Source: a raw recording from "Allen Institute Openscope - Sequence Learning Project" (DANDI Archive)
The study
Head-fixed mice on a running wheel passively watch three 2 s natural movie clips (A, B, C: greyscale close-ups of mice and their surroundings) while two-photon microscopy images four visual cortical areas at two depths each. Random-order sessions come before and after training sessions in which A-B-C repeats for 50 minutes. The study asks whether cortical neurons come to predict a learned sequence.

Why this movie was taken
It is one recording of many, not chosen for its content. It is a training session with no earlier one on record, repeats 130-140 of 500, 13 min in. Awake female mouse 688425, 145 days old, Cux2-CreERT2;Camk2a-tTA;Ai93(TITL-GCaMP6f); lateromedial visual cortex (LM), 175 µm deep. GCaMP6f in upper-layer excitatory neurons brightens when a cell fires. Left: fluorescence, fixed contrast. Right: same field as dF/F against each pixel's median in this clip, 0% (black) to +49% (white); flickering speckle is noise. There are 142 frames over 59.32 s, each averaging 4 raw frames (about 0.42 s apart), so fast events are blurred; smoothed, 1.2 µm per pixel, motion-corrected by the authors. Clips run back to back, A starting at 0.8 s, B at 2.8, C at 4.8, then about every 6 s. Running speed is 0 cm/s throughout.

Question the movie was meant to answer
Which cells, if any, change in brightness as the sequence repeats, and is the timing related to particular clips?

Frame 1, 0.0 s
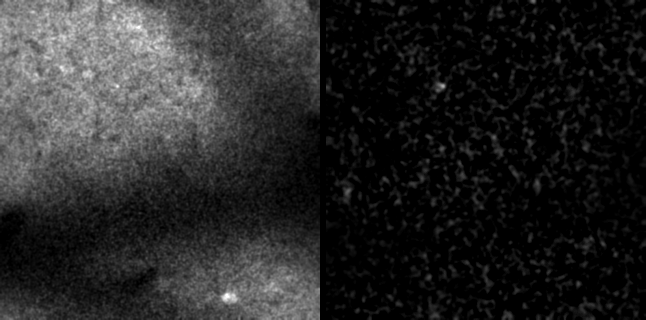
These are layer 2/3 excitatory neurons in LM, a higher visual area that, from other work, receives strong input from primary visual cortex along with feedback from other areas. When such a neuron spikes, voltage-gated channels admit calcium and GCaMP6f brightens within tens to hundreds of milliseconds, then fades over several hundred more. Upper-layer cells typically fire sparsely, so a given clip should engage only a few. The experiment asks whether repeating A-B-C makes some cells respond to, or anticipate, particular clips. A response recurring every 6 s would suggest locking to the sequence, but fixed order alone cannot separate visual drive from prediction.

The network is mostly quiet now, in the last 0.8 s of a C clip, with the mouse still. One soma-sized spot in the larger patch of labelled tissue stands above its own median, so that neuron has probably fired recently; a fainter patch near that tissue's edge is hardly above noise. Near the opposite border, a cell is bright in raw fluorescence but absent from dF/F, so it is at its usual level, perhaps from high indicator expression or sustained calcium. The diffuse glow is largely neuropil, dendrites and axons; the broad dark band is probably shadow from an overlying surface vessel, where activity would be hard to detect.

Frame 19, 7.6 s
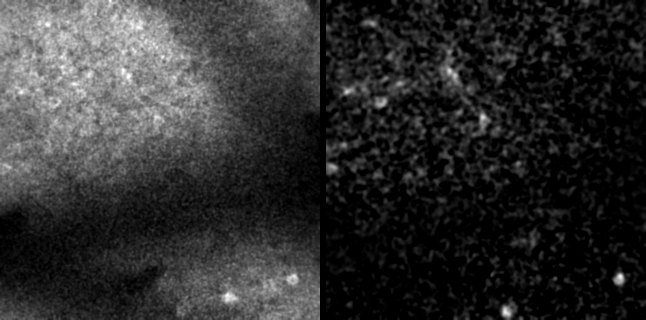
The population moves from single cells firing in turn to a brief, shared activation. Most samples up to 7.2 s show only one or two active cells, but several fire around the end of B: a smaller-patch soma is intense at 4.2 s, 1.4 s into B, and by 4.6 s an edge cell and a neuron near the larger patch's outer margin have joined it. The margin neuron is still bright at 5.0 s, 0.2 s into C, and gone by 5.5 s. Because it was already active at 4.6 s, in a sample that straddles the clip change, late-B drive fits at least as well as C onset. The neuron active at 0.0 s hardly rises in this C, so it shows no locking so far.

A vessel-side neuron flares alone at 7.2 s, 0.4 s into A. At 7.6 s, 0.8 s into A, several somata brighten across both patches, two of them strongly in the smaller one. A streak between spots in the larger patch is probably a calcium-filled dendrite, and neuropil rises by about 8% across the larger patch but not the smaller one, suggesting shared local input. A-driven input could explain this, but the previous A showed nothing comparable, so an arousal change or spontaneous event is as plausible. Brief tissue movement cannot be excluded, although the fixed structure is not clearly blurred.

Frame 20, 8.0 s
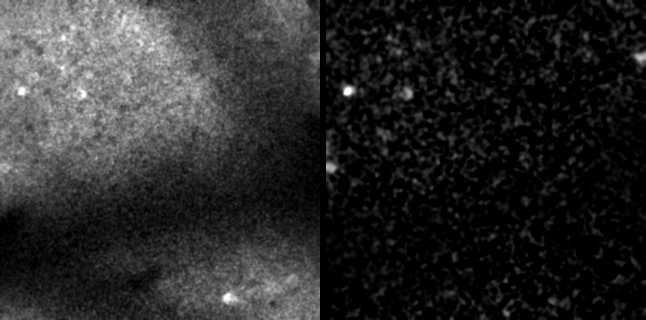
Activity narrows from the brief shared rise to a few individual neurons, 1.2 s into A. In the larger patch, one neuron that was only weakly raised at 7.6 s is now strongly active, so it probably fired a burst in the last few hundred milliseconds. A second soma nearby is newly and moderately active; its partial ring fits GCaMP6f filling the cytoplasm around a dimmer nucleus. Another source brightens at the far border, while one at the opposite edge stays raised.

The streak and both strong cells in the smaller patch have dropped to near baseline within one sample, and the neuropil rise has fallen to about a third. Small GCaMP6f transients can fade this fast, and the tissue's fixed structure was about as sharp during the rise as in neighbouring samples, so a short burst of shared activity fits better than a large focal shift; a very brief movement remains possible. The newly active neurons respond at different times within one A, and only later repeats can show whether that timing is tied to the clip.

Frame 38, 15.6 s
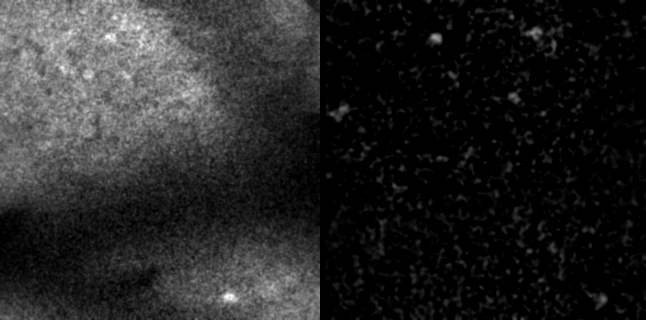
The population keeps firing sparsely, but several cells now repeat at similar sequence times, most clearly around the B-to-C change. The smaller-patch soma that was intense late in the first B fires again at 10.1 s, 1.3 s into this B. The edge cell follows at 10.5 s, and the margin neuron of 5.0 s is intense at 10.9 s, 0.1 s into C, then nearly gone by 11.4 s. The order broadly matches the previous change, so drive from late B into C is likely, though two repeats could be chance. The edge cell was already strong 0.3 s before C, probably too early for C's own input. A strong smaller-patch cell from 5.5 s also returns, from 10.9 to 11.8 s.

Other hints are weaker. The edge neuron that stayed raised at 8.4 s brightens again at 13.9 and 14.3 s, 1.0 to 1.5 s into this A. A weak soma near the larger patch's vessel-side margin rises from 9.3 to 10.1 s and again at 15.6 s (0.5 to 1.3 and 0.8 s into B). The burst neuron from 8.0 s barely rises in this A. An inner neuron that flared early in the first B is intense at 15.1 s, 0.3 s into B, although it also fired at 0.8 s. At 15.6 s several scattered somata are modestly active, without the earlier neuropil rise.

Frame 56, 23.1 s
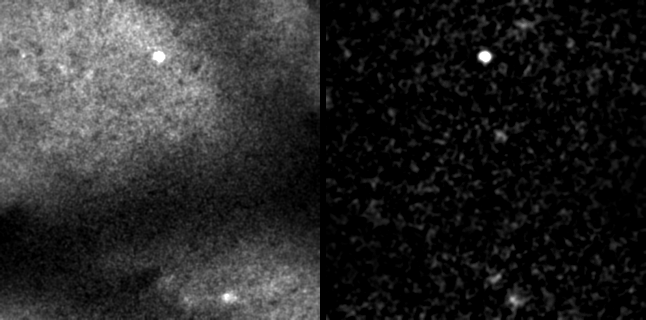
Clip timing now organises activity both within B and at the B-to-C change. The margin neuron is active at 16.8 s and intense at 22.7 and 23.1 s, so it has fired, in the same place, at all four B-to-C changes so far. At 22.7 s it is already intense in a sample that starts just before C, so late-B drive or anticipation explains its start at least as well as rapid C drive. The edge cell joins strongly at 16.8 s and only weakly at 22.7 s. The smaller-patch late-B soma fires about 1.5 s into both B clips, weakly in the first.

During B, the weak vessel-side soma of 15.6 s becomes strong at 21.5 s, 0.6 s into B. Three modest sources from 15.6 s return with it: one near the far edge, one beyond the margin and one in the smaller patch. They are largely absent in the C and A between, so shared drive from B's content is likely. The inner neuron of 15.1 s also returns, more weakly, at 21.0 s, 0.2 s into B.

The neuron seen at 0.0 s fires at 18.1 s, 1.3 s into C, with a vessel-side soma, matching its earlier timing. An edge cell stays strong from 18.1 s until A begins. A is nearly silent at 19.4 s, and the burst neuron of 8.0 s rises only weakly, 1.3 s into it.

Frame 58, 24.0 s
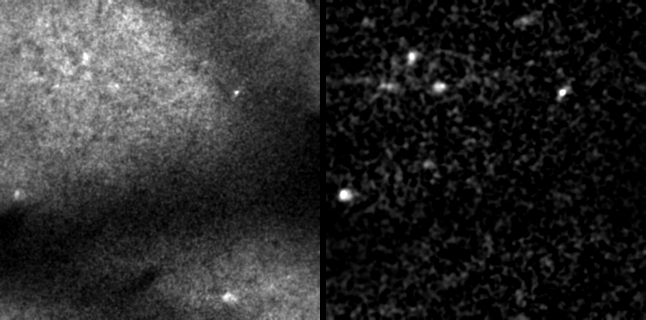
A different set of neurons takes over during C. The strong margin neuron falls from its peak 0.3 s into C to a faint remnant by 0.8 s, so its firing was probably a brief burst that stopped while C continued. That ties it to the B-to-C transition rather than to sustained drive from C, though the fall is fast even for GCaMP6f.

By 1.2 s into C, two somata inside the larger patch and one at its vessel-side border rise abruptly from near baseline, with a weaker source nearby. The same three were raised at 18.1 s, 1.3 s into the previous C, one of them only weakly, and one was active at 0.0 s, 1.2 s into an earlier C. Drive from this moment of C is therefore the likeliest cause. A small source beyond the margin was already faintly raised at 0.8 s; its size suggests a process or a partly sectioned soma. Faint lines alongside may be dendrites, and the fixed structure and the persistently bright cell stay sharp, so a focal shift is unlikely to explain the group.

The smaller patch shows no strong response like the one at 11.8 s, 1 s into C; that cell was also silent in the C between, which weakens its C-locking.

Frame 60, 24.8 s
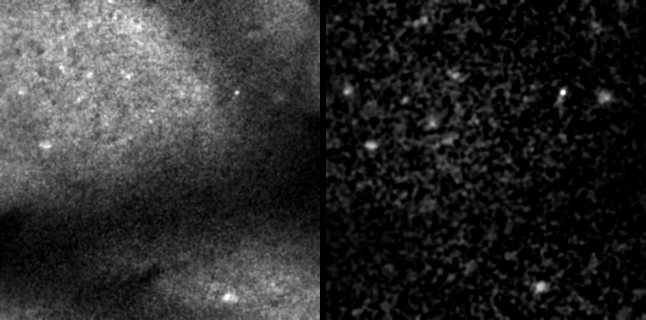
The population turns over within the last 0.8 s of C. The strong vessel-side neuron and the two inner somata from 24.0 s fall close to baseline, one of the inner pair within a single sample. They probably fired brief bursts, so none carries sustained C activity.

By 24.8 s a new group is modestly active: two neurons toward the larger patch's outer side, weaker sources inside it, one beyond its margin and a soma beside the persistently bright cell in the smaller patch. That last soma was already faintly raised at 24.4 s, so its rise began in late C. This sample straddles the C-to-A boundary, so late-C drive explains the others at least as well as anticipation of A, and A's own input would barely have had time to register.

The small source beyond the margin has stayed active since 0.8 s into C, suggesting continued firing or a long-lasting local calcium signal. Its sharpness argues against a large focal shift, though a slight one could still contribute to the turnover.

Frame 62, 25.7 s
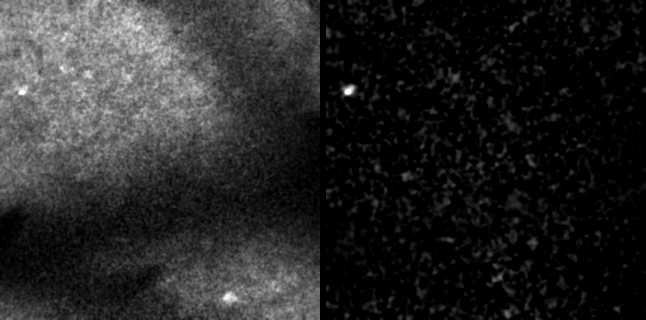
The late-C group does not carry over into A: within 0.4 s nearly all its members fall to baseline, leaving single neurons firing in turn. One neuron near the larger patch's vessel-side border flares at 25.2 s, 0.4 s into A, and is nearly gone by 25.7 s. The same neuron fired at 7.2 s and more weakly at 13.0 s, 0.2 to 0.4 s into earlier A clips, and left only a trace in the last one, so early-A visual drive of variable strength is likely.

By 25.7 s, 0.9 s into A, an outer-edge neuron is strongly active. It was modestly raised at 24.8 s and near baseline at 25.2 s, so it probably fired again rather than building one continuous response. It is the burst neuron of 8.0 s, which also rose weakly at 20.2 s, and not the edge cell active at 8.4 and 14.3 s. Its three responses, 0.9 to 1.3 s into A, revive it as an A candidate.

The small source beyond the margin disappears almost completely in one sample, alongside several others. The tissue's fixed structure does not blur at this moment, so calcium decay after brief firing is the simplest reading, though slight axial motion cannot be excluded.

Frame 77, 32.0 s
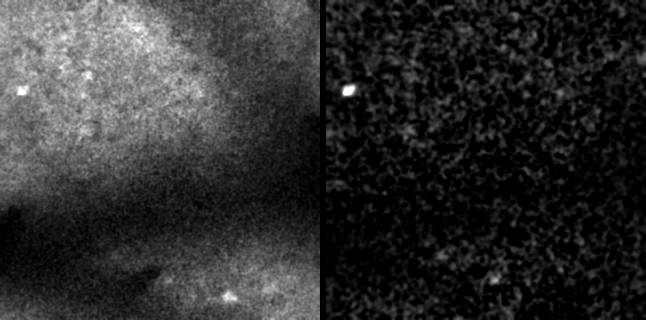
Several clip-timed responses now have firm support. The outer-edge neuron of 8.0 and 25.7 s is intense again at 32.0 s, 1.2 s into A, and near baseline in the B and C samples between and early in this A. The vessel-side neuron of 25.2 s repeats at 31.1 s, 0.3 s into A. Staggered feedforward drive from successive moments in A is the simplest reading, though fixed order leaves prediction possible.

The vessel-side margin soma rises from 27.3 to 28.2 s, 0.5 to 1.4 s into B. Its partner near the far edge joins it, strongest at 27.8 s; this lies close to the A neuron but is a separate cell. The smaller-patch late-B soma follows at 28.2 s, so part of the B group returns in order.

At 28.6 s, just before C, the edge cell is strong and the margin neuron is rising. The margin neuron is intense by 29.0 s, 0.2 s into C, its fifth B-to-C change in succession. An inner neuron bursts at 29.9 s, 1.1 s into C, and is one of the somata active at 24.0 s. Its vessel-side partner stays silent, so the mid-C group does not always fire together.

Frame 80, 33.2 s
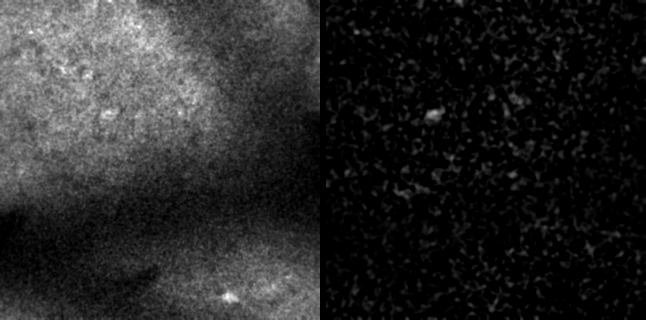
The A-timed edge neuron stops firing before A ends, and activity passes to a different cell early in B. Its calcium signal drops sharply by 32.4 s, 1.6 s into A, and is lost in the noise by 32.8 s, at about the A-to-B boundary. This stepped fade fits GCaMP6f decaying after a short burst and calcium being cleared, so the cell probably responds to a brief moment in A rather than to the whole clip. The persistently bright cell stays sharp, making a focal shift a weaker explanation for this loss. A weak source in the smaller patch also disappears by 32.4 s.

Almost no cell is clearly active at the boundary, so there is no sign here of strong anticipation of B. By 33.2 s, 0.4 s into B, one inner neuron of the larger patch becomes moderately active, and its soma also brightens in raw fluorescence. Early B drive could explain it, but this is one event and chance firing is equally possible.

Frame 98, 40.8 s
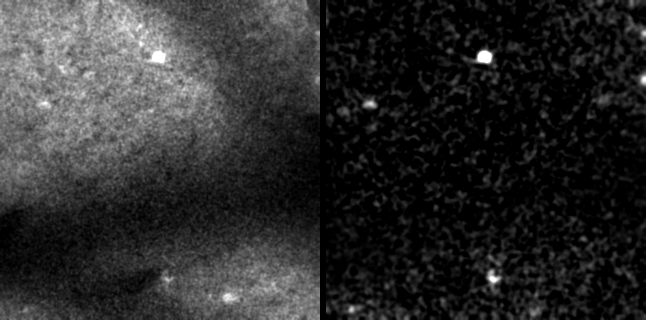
The network runs through short bursts, mostly by cells that fired at the same sequence times before. The vessel-side margin soma is strong at 33.7 s, 0.8 s into B. The margin neuron and the edge cell are intense at 34.9 s, 0.1 s into C, and silent by 35.8 s. The mid-C inner and vessel-side somata of 24.0 s then return modestly by 36.2 s, and the early-A neuron fires at 37.0 s, 0.2 s into A.

Later in A, at 37.9 s, the edge cell of 8.4 and 14.3 s is strong together with two smaller-patch somata, while the outer-edge A neuron rises only weakly. By 38.3 s, 1.5 s into A, an inner neuron fires strongly, its ring showing GCaMP6f around a dimmer nucleus. At 39.5 s, 0.7 s into B, the vessel-side margin soma and its far-edge partner fire strongly together, and the partner lasts until 40.4 s.

By 40.8 s the margin neuron fires intensely, at its seventh B-to-C change in a row, a faint line beside it probably a calcium-filled dendrite. The edge cell is silent this time. A smaller-patch soma joins it, as it did modestly at 23.1 and 29.0 s, but that soma also fired in A at 37.9 s. Late-B drive, anticipation and rapid C drive remain inseparable.

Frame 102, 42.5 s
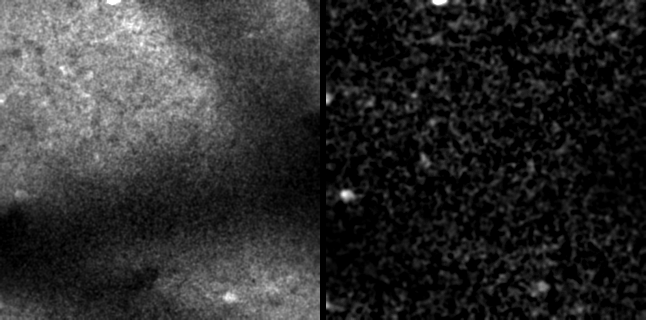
Activity passes from the B-to-C neuron to a different set as C proceeds. The margin neuron stays strongly active 0.4 s into C but is near baseline by 0.9 s, as after every earlier B-to-C change. This favours a brief response around the transition over sustained drive from C. The smaller-patch soma weakens and vanishes with it; that patch is slightly less sharp at 41.2 s, so a small focal shift could contribute to its loss.

By 0.9 s into C, a vessel-side soma of the larger patch has switched on. It stays bright at 1.3 s and dims by 1.7 s, probably reflecting a longer burst, and it is the vessel-side cell active at 18.1 and 24.0 s. A small inner source at 1.3 s is the mid-C inner neuron of 24.0 and 29.9 s. The mid-C group therefore recurs, with each member's strength varying from one repeat to the next.

At 42.5 s, just before A, an edge neuron fires intensely, while the soma beside the persistently bright cell rises weakly, in the same place as late in C at 24.8 s. Late-C drive and anticipation of A both remain possible.

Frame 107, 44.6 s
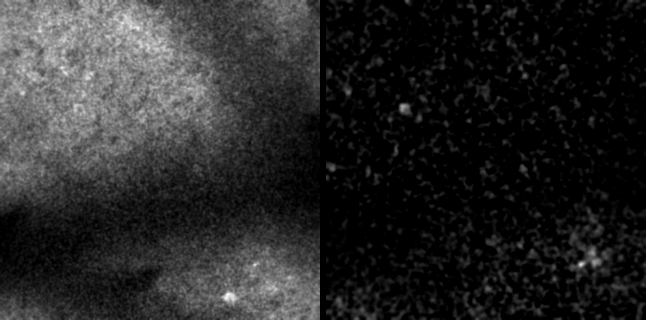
The network runs through a relay of different neurons during A, more active than the near-silent A at 19.4 s. The edge neuron that fired just before A fades over its first 0.5 s. At 42.9 s, around A onset, several modest somata are active, including an inner source and a cell beyond the margin that were raised at 24.8 s, so part of that late-C group has returned. At 0.5 s into A, a margin neuron distinct from the B-to-C cell is strong, together with the smaller-patch soma that usually fires late in B, which is therefore not strictly B-specific.

The margin neuron disappears by 1.0 s, while an outer neuron already rising reaches its peak. The outer-edge A neuron of 8.0, 25.7 and 32.0 s is active from 1.0 s, peaks at 1.4 s and is faint by 1.8 s, again at its usual time. An inner soma with a dimmer centre switches on at 1.4 s and persists weakly at 1.8 s; it is the ring-shaped neuron of 38.3 s, which makes it a late-A candidate. Staggered image content could drive this succession, with some spontaneous firing added. By 1.8 s, small sources and surrounding neuropil rise modestly in the smaller patch, perhaps reflecting local input.

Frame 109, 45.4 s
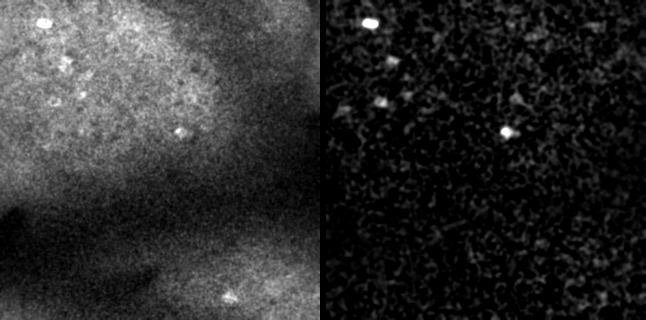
The A-to-B change brings a partly new set of neurons into play, and the late-A activity ends. By 0.2 s into B, the inner soma and the rise in the smaller patch are lost, while the outer neuron that peaked at 43.8 s, in A, fires intensely again and stays bright at 0.6 s. Strong firing in both clips weakens any clip preference, so irregular bursting fits as well as fast B drive. An inner neuron active at 0.2 s is the one that fired 0.2 to 0.3 s into B at 15.1 and 21.0 s, so early-B drive is plausible for it.

By 0.6 s into B, a margin neuron of the larger patch flares from near baseline, with several inner somata moderately raised, one with a dimmer nuclear centre in raw fluorescence. This neuron has not been clearly active before and is not the B candidate, which rises only modestly, at its usual time, nearer the outer side of that margin. The persistently bright cell and its patch have softened slightly, so a small focal shift may contribute there, but the larger patch's fixed structure stays sharp.

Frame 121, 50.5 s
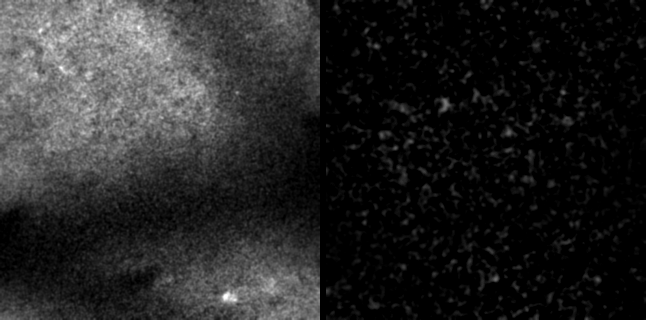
The network falls quiet in late B, fires at the B-to-C change and then holds an unusually long group in C. Nearly all the 45.4 s activity is gone by 46.3 s, 1.5 s into B. At 46.7 s, in a sample spanning the change, the margin neuron and the edge cell are intense. The margin neuron stays bright at 47.1 s and is gone by 48.0 s, its eighth B-to-C change in succession.

From 47.5 s, the outer neuron, a ring-shaped inner soma and the margin neuron of 45.4 s fire strongly in the same places and stay raised for a second or more. They were not consistently active in earlier C clips, so a spontaneous or state-dependent bout fits better than clip drive. At 48.0 s, 1.2 s into C, the mid-C inner neuron of 24.0 s joins at its usual time, with the small source beyond the margin.

The outer and margin neurons remain active near the C-to-A boundary. The early-A vessel-side neuron fires at 49.2 s, 0.3 s into A, while the small source lingers. At 50.1 s, 1.2 s into A, an inner neuron is strong and the outer-edge A neuron rises weakly, on time. By 50.5 s, late in A, the field is almost silent.

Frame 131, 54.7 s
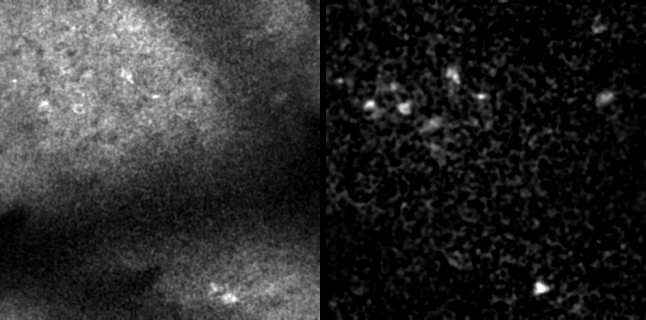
The population moves through brief responses in B, at the clip change and in mid-C, and ends in a late-C group that resembles an earlier one. The outer neuron of 45.4 s fires again from the start of B to 0.5 s into it. The vessel-side margin soma follows strongly at 51.7 s, 0.8 s into B, as it has, at varying strength, in nearly every B so far. The smaller-patch late-B soma is active at 52.2 s.

At 52.6 s, 0.3 s before C, the edge cell is already strong while the margin neuron is only starting to rise. By 53.0 s the margin neuron is intense, its ninth B-to-C change in a row, and it is gone by 53.9 s. The edge cell probably started too early for C's own input, so late-B drive or anticipation fits it better. The inner and vessel-side mid-C neurons fire at 53.9 s, 1.0 s into C.

By 54.7 s, just before A, several larger-patch somata, one cell beyond the margin and the soma beside the persistently bright cell are active together. At least four are in the same places as at 24.8 s, and some also fired around 42.5 to 42.9 s. Late-C drive that succeeds only in some repeats is simplest, but anticipation of A or a shared state change remains possible.

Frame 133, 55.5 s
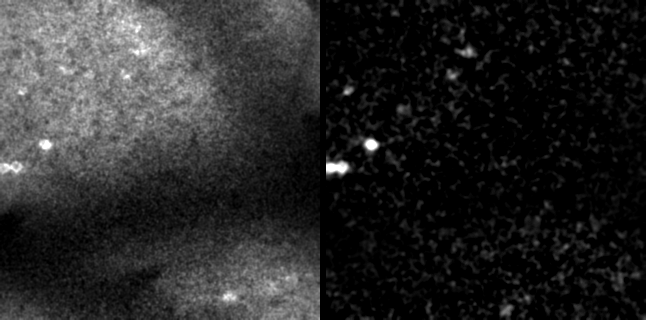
The late-C group winds down as A begins, and a few vessel-side neurons take over with strong firing. The soma beside the persistently bright cell is nearly gone by 55.1 s, about 0.3 s into A. An inner soma and the cell beyond the margin dim first and are lost by 55.5 s, while another inner soma leaves a faint remnant. This stepped loss fits calcium clearance after late-C firing better than one abrupt focal shift.

One soma near the larger patch's vessel-side margin is already active at 55.1 s and much stronger at 55.5 s, so it probably kept firing; it was last modestly active in late C at 24.8 s. Close by, at the field's edge, two touching neurons become intensely bright by 0.7 s into A, only one having been faintly raised before. Their separate rings, GCaMP6f around dimmer nuclei, show two cells rather than one. One of them is the edge cell that fired in A around 8, 14 and 38 s, so A drive is plausible for it, while its neighbour has not stood out before. The early-A neuron of 25.2 and 31.1 s is a separate cell; it fires modestly at 55.1 s, as it has early in nearly every A.

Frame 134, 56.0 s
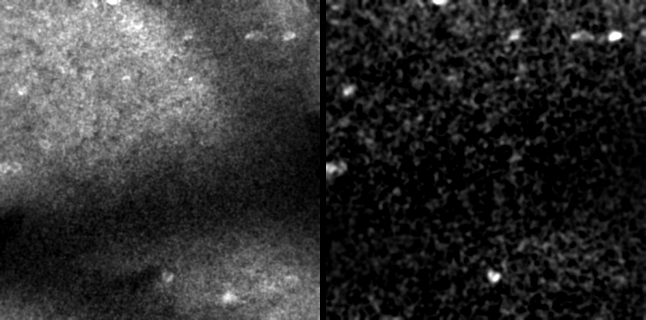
A new set of neurons becomes active 1.1 s into A as the early-A cells subside. The intense vessel-side soma falls close to baseline in one sample, while its touching neighbours dim but remain raised. Their unequal losses fit different burst endings, although the first drop is steep for GCaMP6f.

A strong neuron at the field's border, absent at 55.5 s, now fires, but it is the one that fired just before A at 42.5 s, so its timing does not mark it as an A cell. The established outer-edge A neuron, active in mid-A at 8.0, 25.7, 32.0 and 44.2 s, is the edge soma of the larger patch that stays moderately active, again at its usual time. A soma at the smaller patch's vessel-side margin also switches on, its ring showing a dimmer nucleus; it is the cell that joined the B-to-C neuron at 40.8 s and also fired in A at 37.9 s, so it is not tied to one clip.

Three more sources appear together beyond the larger patch's margin, and neuropil rises slightly, as at 7.6 s. Shared input is possible, but these sources are flattened along one line and the tissue around them is briefly less sharp, so tissue movement or a focal shift probably contributes.

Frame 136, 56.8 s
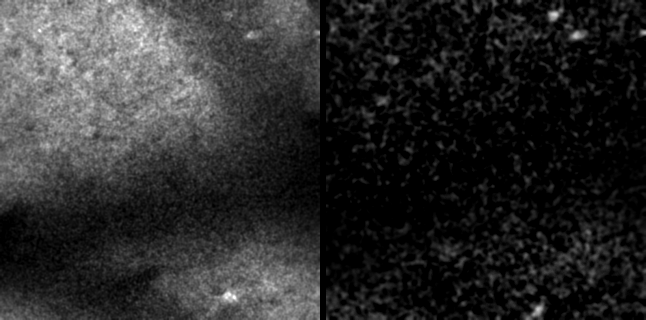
The neurons active in mid-A finish their bursts, leaving only a few sources active at the A-to-B boundary. The outer-edge A neuron is almost gone by 56.4 s, 1.5 s into A, just as it faded before A ended around 32 s. The separate border neuron is still strong then and falls close to baseline by 56.8 s. The vessel-side soma in the smaller patch declines in steps, consistent with calcium clearance, while the touching neighbours from early A are lost sooner.

The three sources beyond the margin now diverge: one peaks at 56.4 s and vanishes, the strongest nearly disappears, and the third is lost but returns by 56.8 s. This lack of a common course weakens my movement explanation and favours separate firing, though a brief focal shift could still hide and restore the third.

Another source near them stays raised from 56.4 s, and one at the smaller patch's outer edge appears only at the boundary. A source in the same place was active at the A-to-B change at 26.9 s, so late-A drive is plausible, although most other changes lacked it. Anticipation of B is possible too; B's own input has had almost no time.

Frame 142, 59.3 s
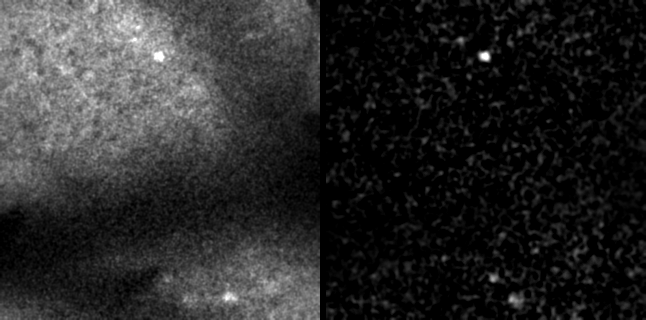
The population relays through brief responses in B, then fires strongly at C onset. The outer neuron fires intensely 0.4 s into B, the same cell that fired early in the previous two B clips, and is silent one sample later. At 57.6 s, 0.8 s into B, a neuron beyond the larger patch's margin peaks, then fades over the next sample. It is one of the modest B sources of 15.6 and 21.9 s, now strong, while the usual vessel-side B soma barely rises, so members of the B group vary in strength. By 1.3 s the far-edge B partner and the smaller-patch late-B soma are active again; the latter is a different cell from the late-C soma beside the persistently bright cell.

At 58.9 s, around C onset, the margin neuron jumps from baseline to intense and remains strong 0.5 s into C, with the edge cell and the smaller-patch soma briefly joining. It has now fired at all ten B-to-C changes, probably as a short burst each time. No ramp is visible at 58.5 s, and in some earlier repeats its rise began in samples starting 0.1 to 0.3 s before C. Late-B drive therefore fits well, but with a fixed order it cannot be separated here from anticipation, nor fully from rapid C drive.

